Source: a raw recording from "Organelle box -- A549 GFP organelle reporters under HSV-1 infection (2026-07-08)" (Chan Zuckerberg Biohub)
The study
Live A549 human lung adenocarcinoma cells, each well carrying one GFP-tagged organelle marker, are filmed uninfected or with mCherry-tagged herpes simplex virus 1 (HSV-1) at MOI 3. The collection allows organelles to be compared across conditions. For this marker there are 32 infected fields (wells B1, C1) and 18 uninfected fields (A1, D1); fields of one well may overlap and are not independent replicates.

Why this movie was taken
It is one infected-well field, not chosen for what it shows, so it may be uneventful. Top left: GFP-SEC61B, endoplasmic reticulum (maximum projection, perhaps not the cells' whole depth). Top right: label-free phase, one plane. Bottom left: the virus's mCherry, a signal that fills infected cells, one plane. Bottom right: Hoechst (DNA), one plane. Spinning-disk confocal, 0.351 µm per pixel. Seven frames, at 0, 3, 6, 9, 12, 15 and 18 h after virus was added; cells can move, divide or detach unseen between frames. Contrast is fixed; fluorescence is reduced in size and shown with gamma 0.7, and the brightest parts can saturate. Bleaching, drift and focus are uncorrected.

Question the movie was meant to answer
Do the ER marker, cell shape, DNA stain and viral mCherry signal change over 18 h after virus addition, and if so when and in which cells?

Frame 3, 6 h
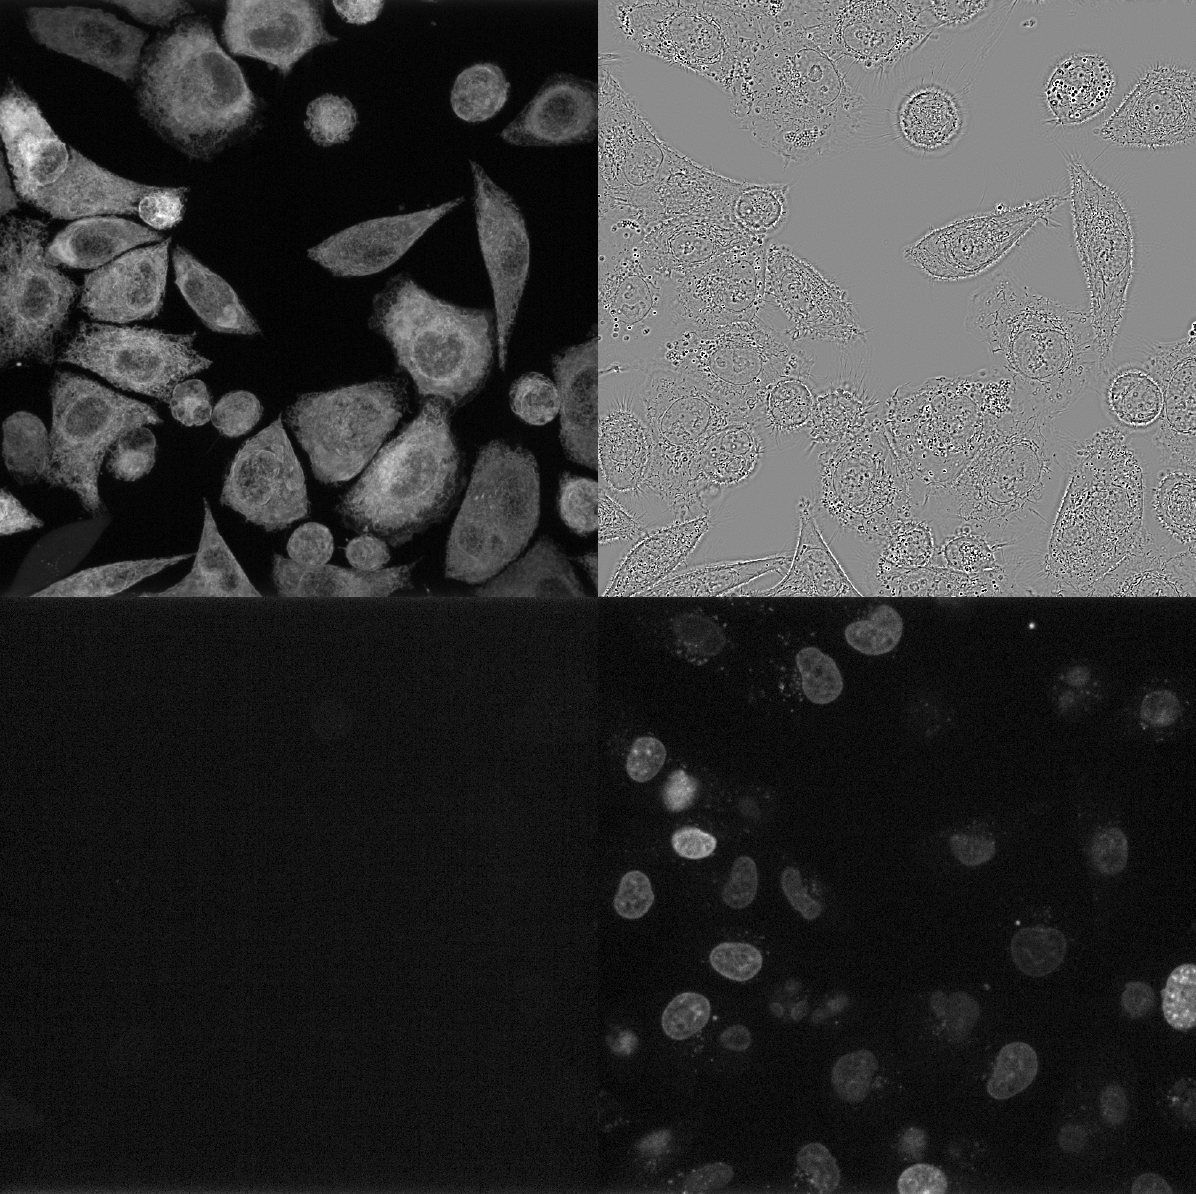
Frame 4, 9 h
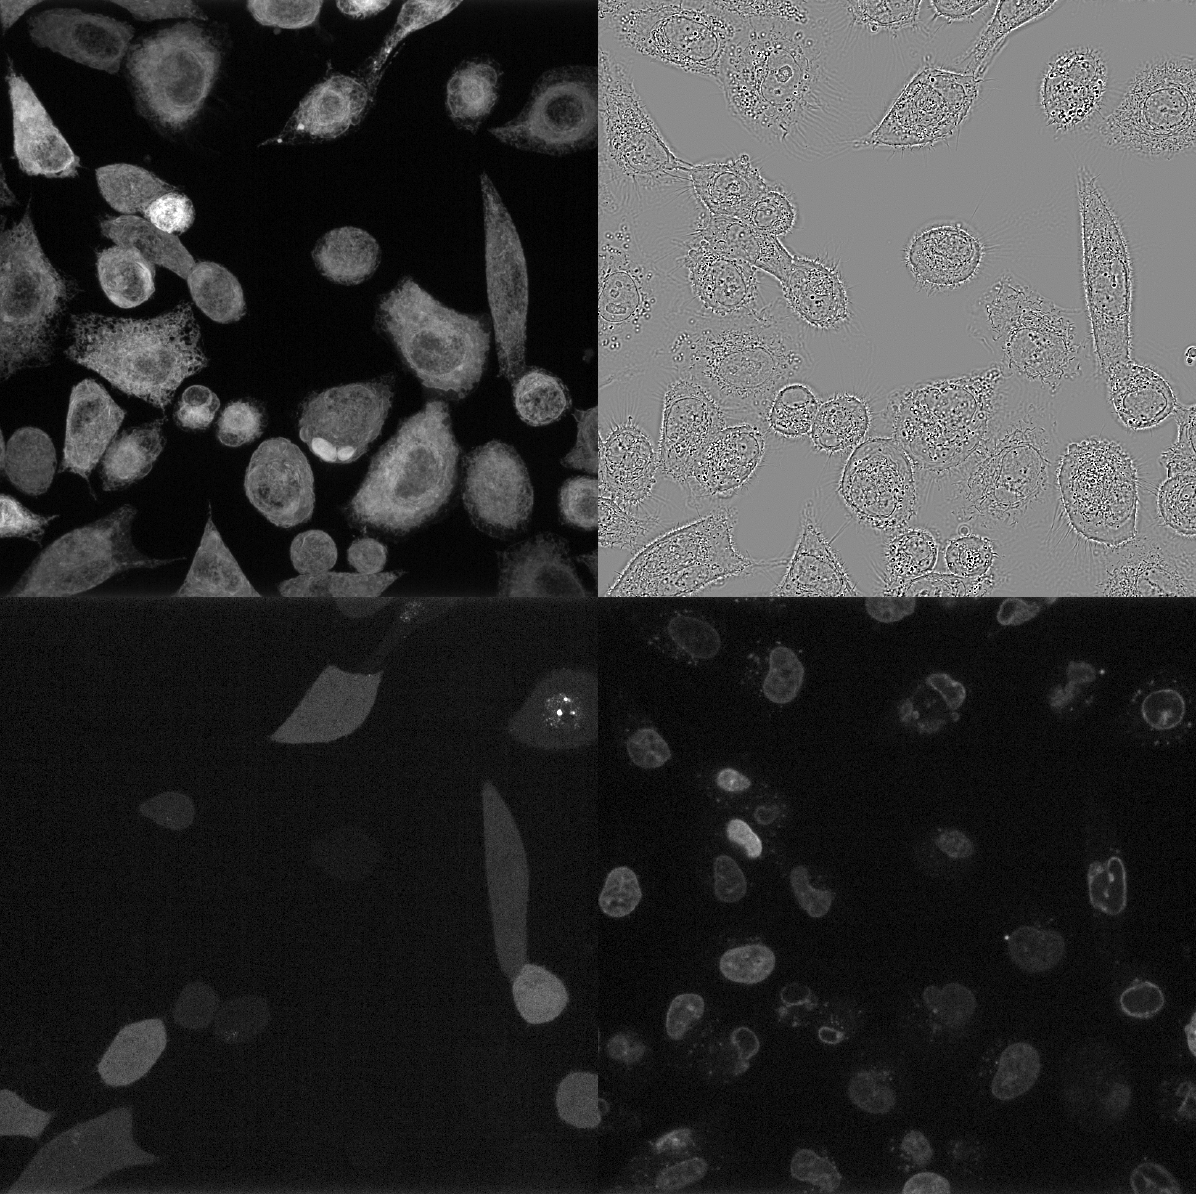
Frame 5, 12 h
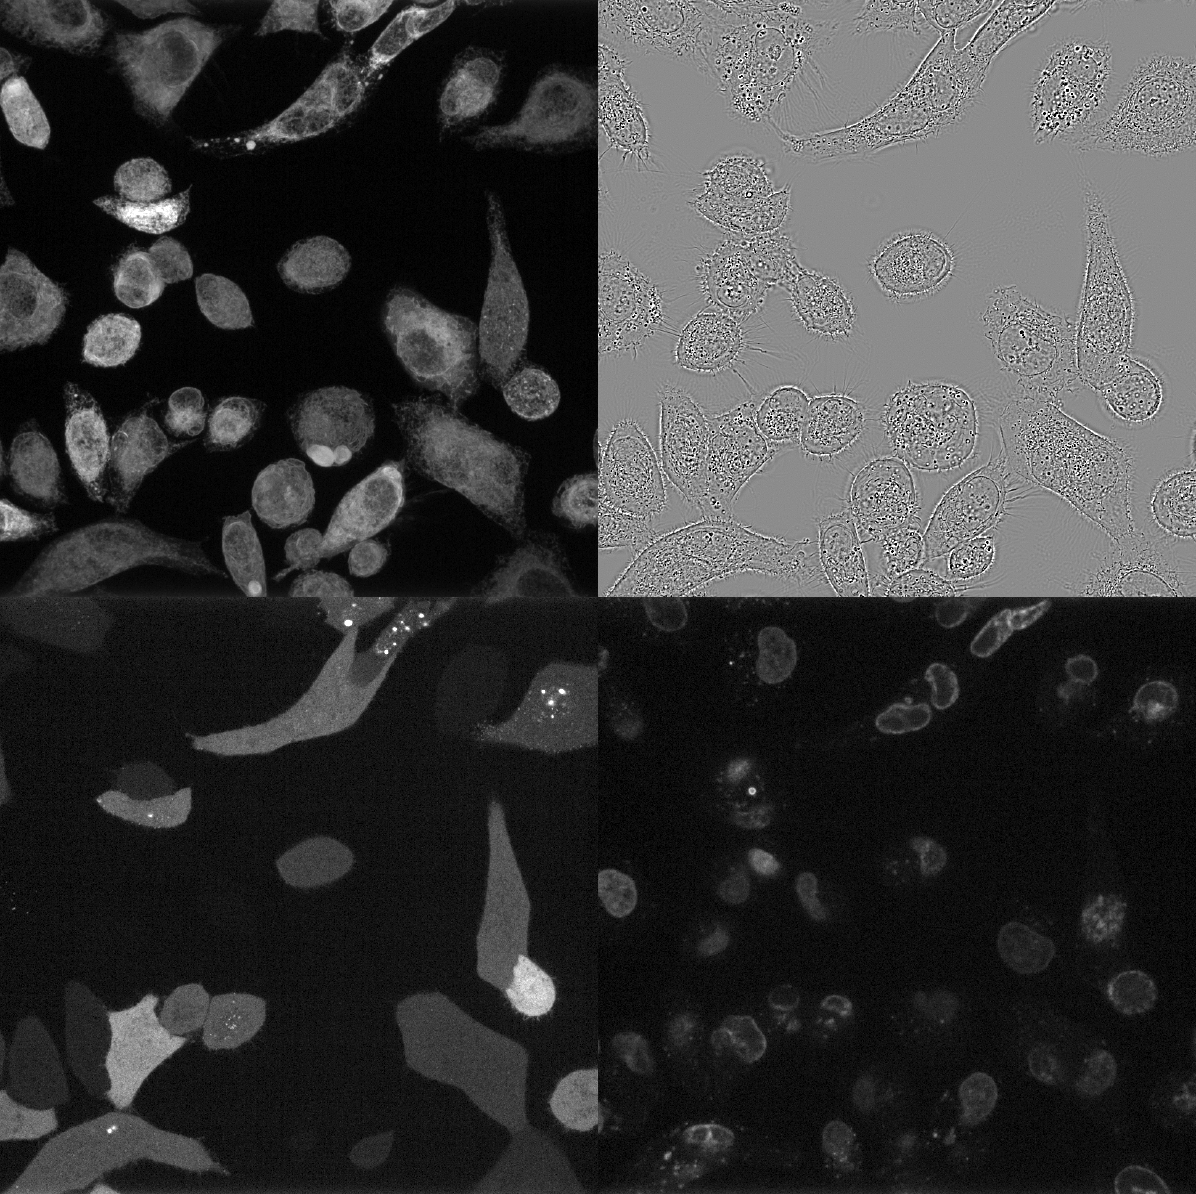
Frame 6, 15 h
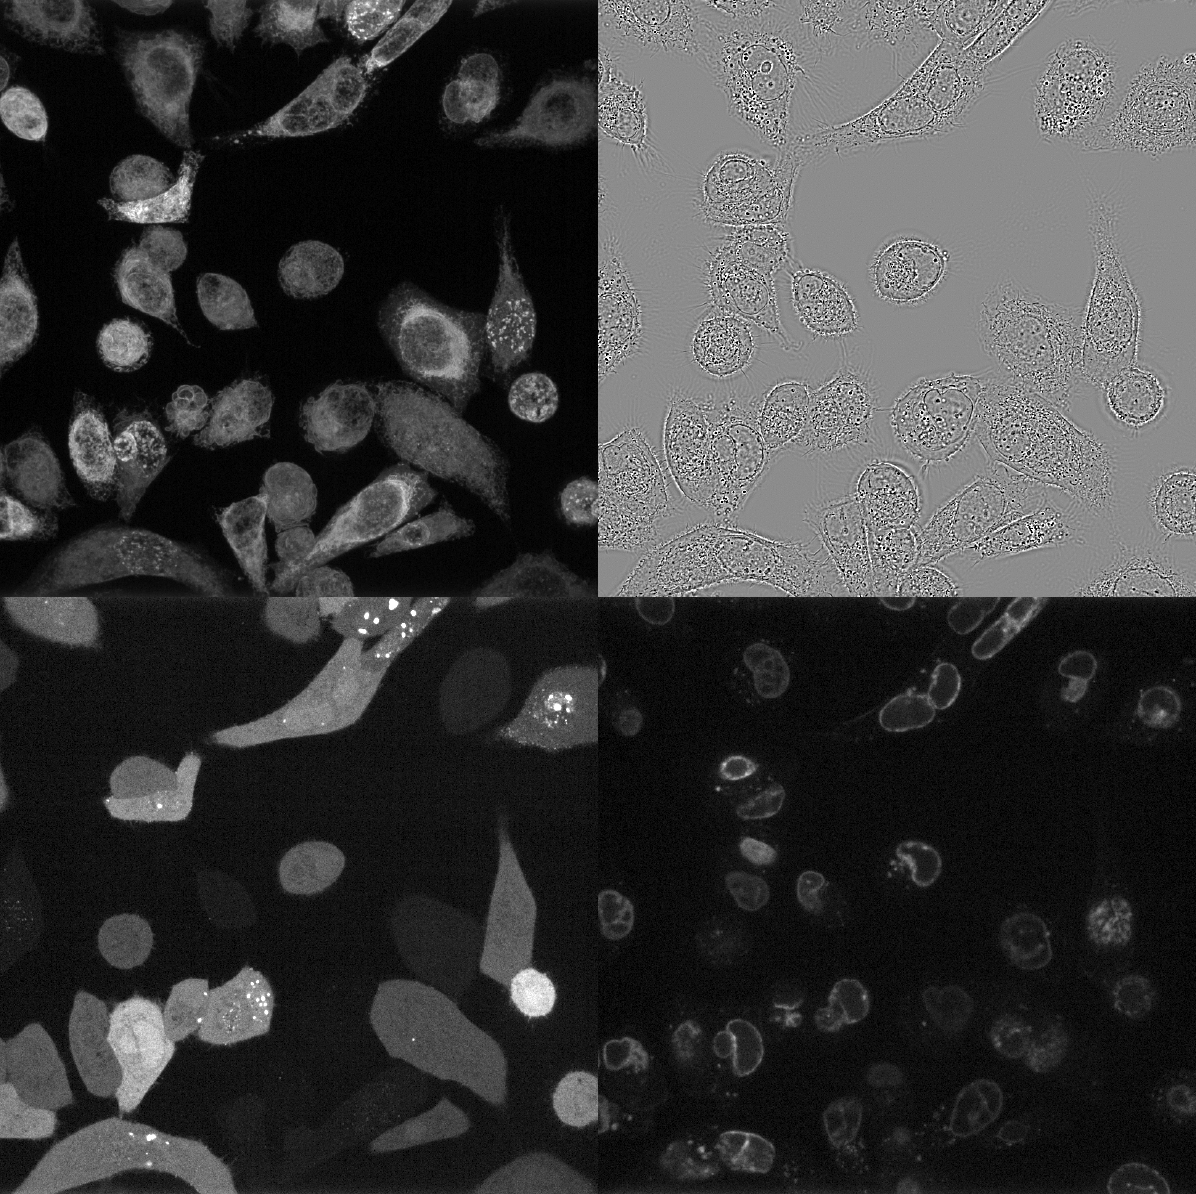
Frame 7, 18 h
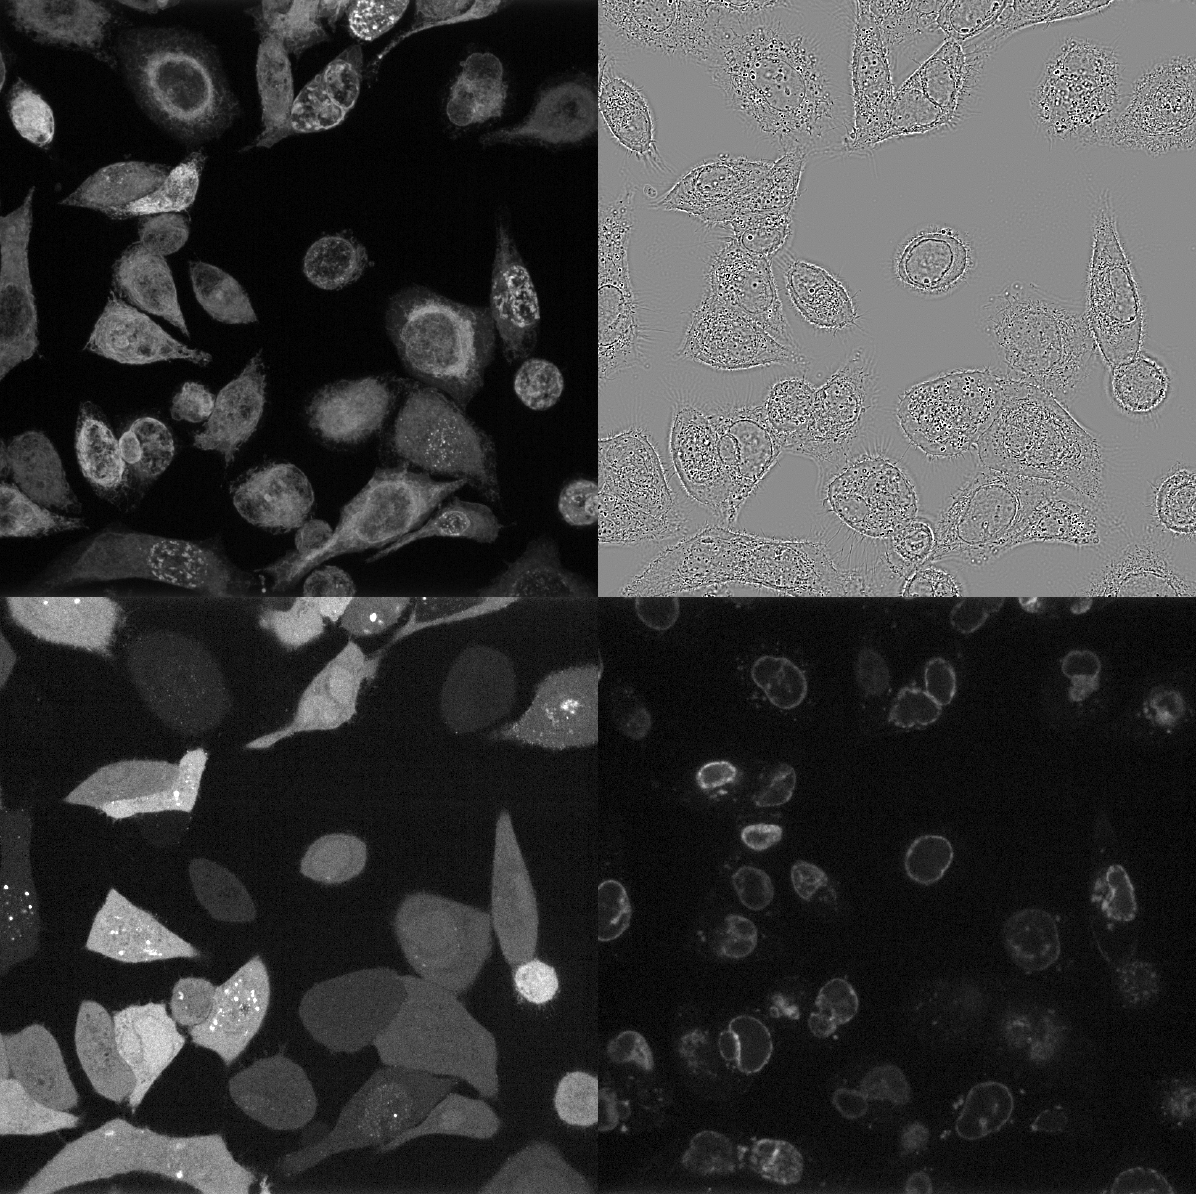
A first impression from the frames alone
SEC61B reorganises into puncta over infected nuclei that coarsen into a patchy network, after expression and DNA rims. The translocon marker condenses over the nucleus while the peripheral ER of the same cells stays comparatively smooth, so this does not look like general ER fragmentation. In the spindle the sequence is mCherry and DNA rim (9 h), fine speckle (12 h), discrete puncta (15 h), then coarse patches and streaks (18 h). The polygonal cell is positive at 12 h but has puncta only by 18 h, so the lag differs between cells. HSV-1 is known to distort and reduplicate nuclear membranes during egress. SEC61B in inner-membrane folds or in ER clusters pressed on the envelope are both inferences, and the projection cannot separate them.

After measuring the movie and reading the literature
Herpes infection gathers an ER marker at nuclei
In all four herpes-infected fields examined, and in neither of two uninfected ones, a membrane protein of the endoplasmic reticulum gathered into bright spots or patches over some nuclei late in infection (mostly 15-18 hours), although most infected nuclei were not flagged by an automatic count and the exact membrane involved is unknown.

What could not be tested comes first. There is no depth information, second ER marker or egress mutant here, so which membrane holds the material, and why, are not shown.

What is seen is real. Herpes simplex virus leaves the nucleus through an envelope continuous with the endoplasmic reticulum. In this field the ER protein GFP-SEC61B gathers over all six named nuclei by 18 h. In four of six, viral mCherry and a DNA rim come first. The spindle goes from faint specks at 12 h to puncta at 15 h and coarse patches at 18 h, with contrast SD 0.17, 0.47 and 0.63; the round neighbour does not coarsen by that measure.

It repeats in three of three other infected fields and is absent by eye from two of two uninfected fields. Median nuclear contrast rises in four of four infected fields and is flat in both controls. An imperfect automatic caller flags 40/252 late nuclei in infected fields against 3/176 in controls. Against a simple virus dose effect, 135 of 170 late mCherry-positive nuclei are not flagged, and the share stays near 20% across mCherry levels. The caller misses coarse networks, so true prevalence is unknown.

In nine chosen nuclei, pooled spots are densest just inside the Hoechst outline; six of nine show this individually and three do not. Eight of nine are patchier than nearby cytoplasm. This favours the envelope. The maximum projection could, however, lay ER above or below a nucleus onto it, and black-point clipping can exaggerate contrast. Neither explains the difference between infected and uninfected fields shown at the same settings. Frames are 3 h apart, so identity between them is inferred.

Two outlines contain one strongly patchy nucleus and one much weaker, and a third possibly does; two other main-movie cells are patchy over both nuclei. The pattern might be local to a nucleus, but cell overlap or fusion would give the same picture.

No paper accompanies the record. The nearest paper I opened reports VAPA puncta and tubules inside nuclei of KSHV-reactivated cells. HSV-1 nuclear membrane folds are known in Us3 mutants, and in wild-type HSV-1 calnexin did not shift to the envelope. The likeliest HSV-1 ER precedent could not be opened. What remains new, as far as I read, is the live SEC61B sequence in HSV-1. The egress link is inference. The archive's 3D stacks could test location.

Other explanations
1. ER pressed on or piled over the outer nuclear membrane, about 25%. For: ER condensation round the nuclear rim in HSV-1 is cited in PMC9262197; a projection places ER above or below the nucleus onto it; 3 of 9 nuclei lack the inside-rim peak. Against: low pooled density 4-8 px outside.
2. Reporter aggregation, or mis-sorting of this tail-anchored reporter without membrane growth, about 10%. Not testable with one marker. Dim uninfected cells also have puncta, but scattered or beside the nucleus.
3. General dying or rounded-cell change, about 5%. Flat infected cells have patches; the few rounded or dividing uninfected cells seen do not, uncounted.
4. mCherry bleed-through or fixed imaging artefact, under 1%: mCherry is smooth where GFP is patchy.
5. SEC61B filling gaps in marginated DNA: not supported; rim correlations are negative in 4 and positive in 5 of 9 nuclei (-0.23 to 0.38).

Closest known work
Nearest opened: PMC12548478 (passages). KSHV reactivation expands the nucleoplasmic reticulum and the ER protein VAPA forms bright intranuclear puncta and tubules. Same: an ER membrane protein becoming punctate then tubular at nuclei. Different: another virus, fixed cells, days, not SEC61B.
PMC6406291 (passages): in HSV-1 VAPB rises slightly at the nuclear envelope and is in both membranes; calnexin NE:ER ratio does not change, which speaks against a general ER shift at the stages they measured.
PMC6681629 (passages): Us3-deleted HSV-1 makes nuclear membrane folds and invaginations by electron microscopy; mutant, fixed.
PMC9262197 (passages): HSV-1 nuclear envelope by X-ray tomography; cites ER condensation at the nuclear rim.
PMC7948757 (term search): HSV-1 organelle reporter study; nothing found for SEC61B, calnexin or PDI.
PMC6107581 (abstract only): ESCRT-III loss gives inner nuclear membrane proliferation.
PMC5446647 (UL34 and ER architecture, HSV-1): not openable, the likeliest closer precedent, unread.
Left as new, as far as read: the live time sequence for SEC61B in HSV-1, and unequal nuclei within one outline.

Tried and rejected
First spot caller printed nothing; a 98th-percentile measure was swamped by cell edges and segmentation errors, flagging control nuclei too; replaced by local-contrast peaks, still imperfect. DNA-gap filling tested, mixed signs. In the spindle, Hoechst is a rim at 9 and 18 h but patchy and filled at 12-15 h, probably a grazing slice. Peripheral ER is not shown to be unchanged: median nucleus-to-surround GFP rises 0 to 18 h in infected fields (main 1.04 to 1.33; others 1.07 to 1.13, 1.02 to 1.27, 1.00 to 1.38) and not in controls (1.10 to 0.84; 1.09 to 1.01), confounded by rounding. Per-cell lag from mCherry onset was not measured. A last SEC61B-HSV search was refused.

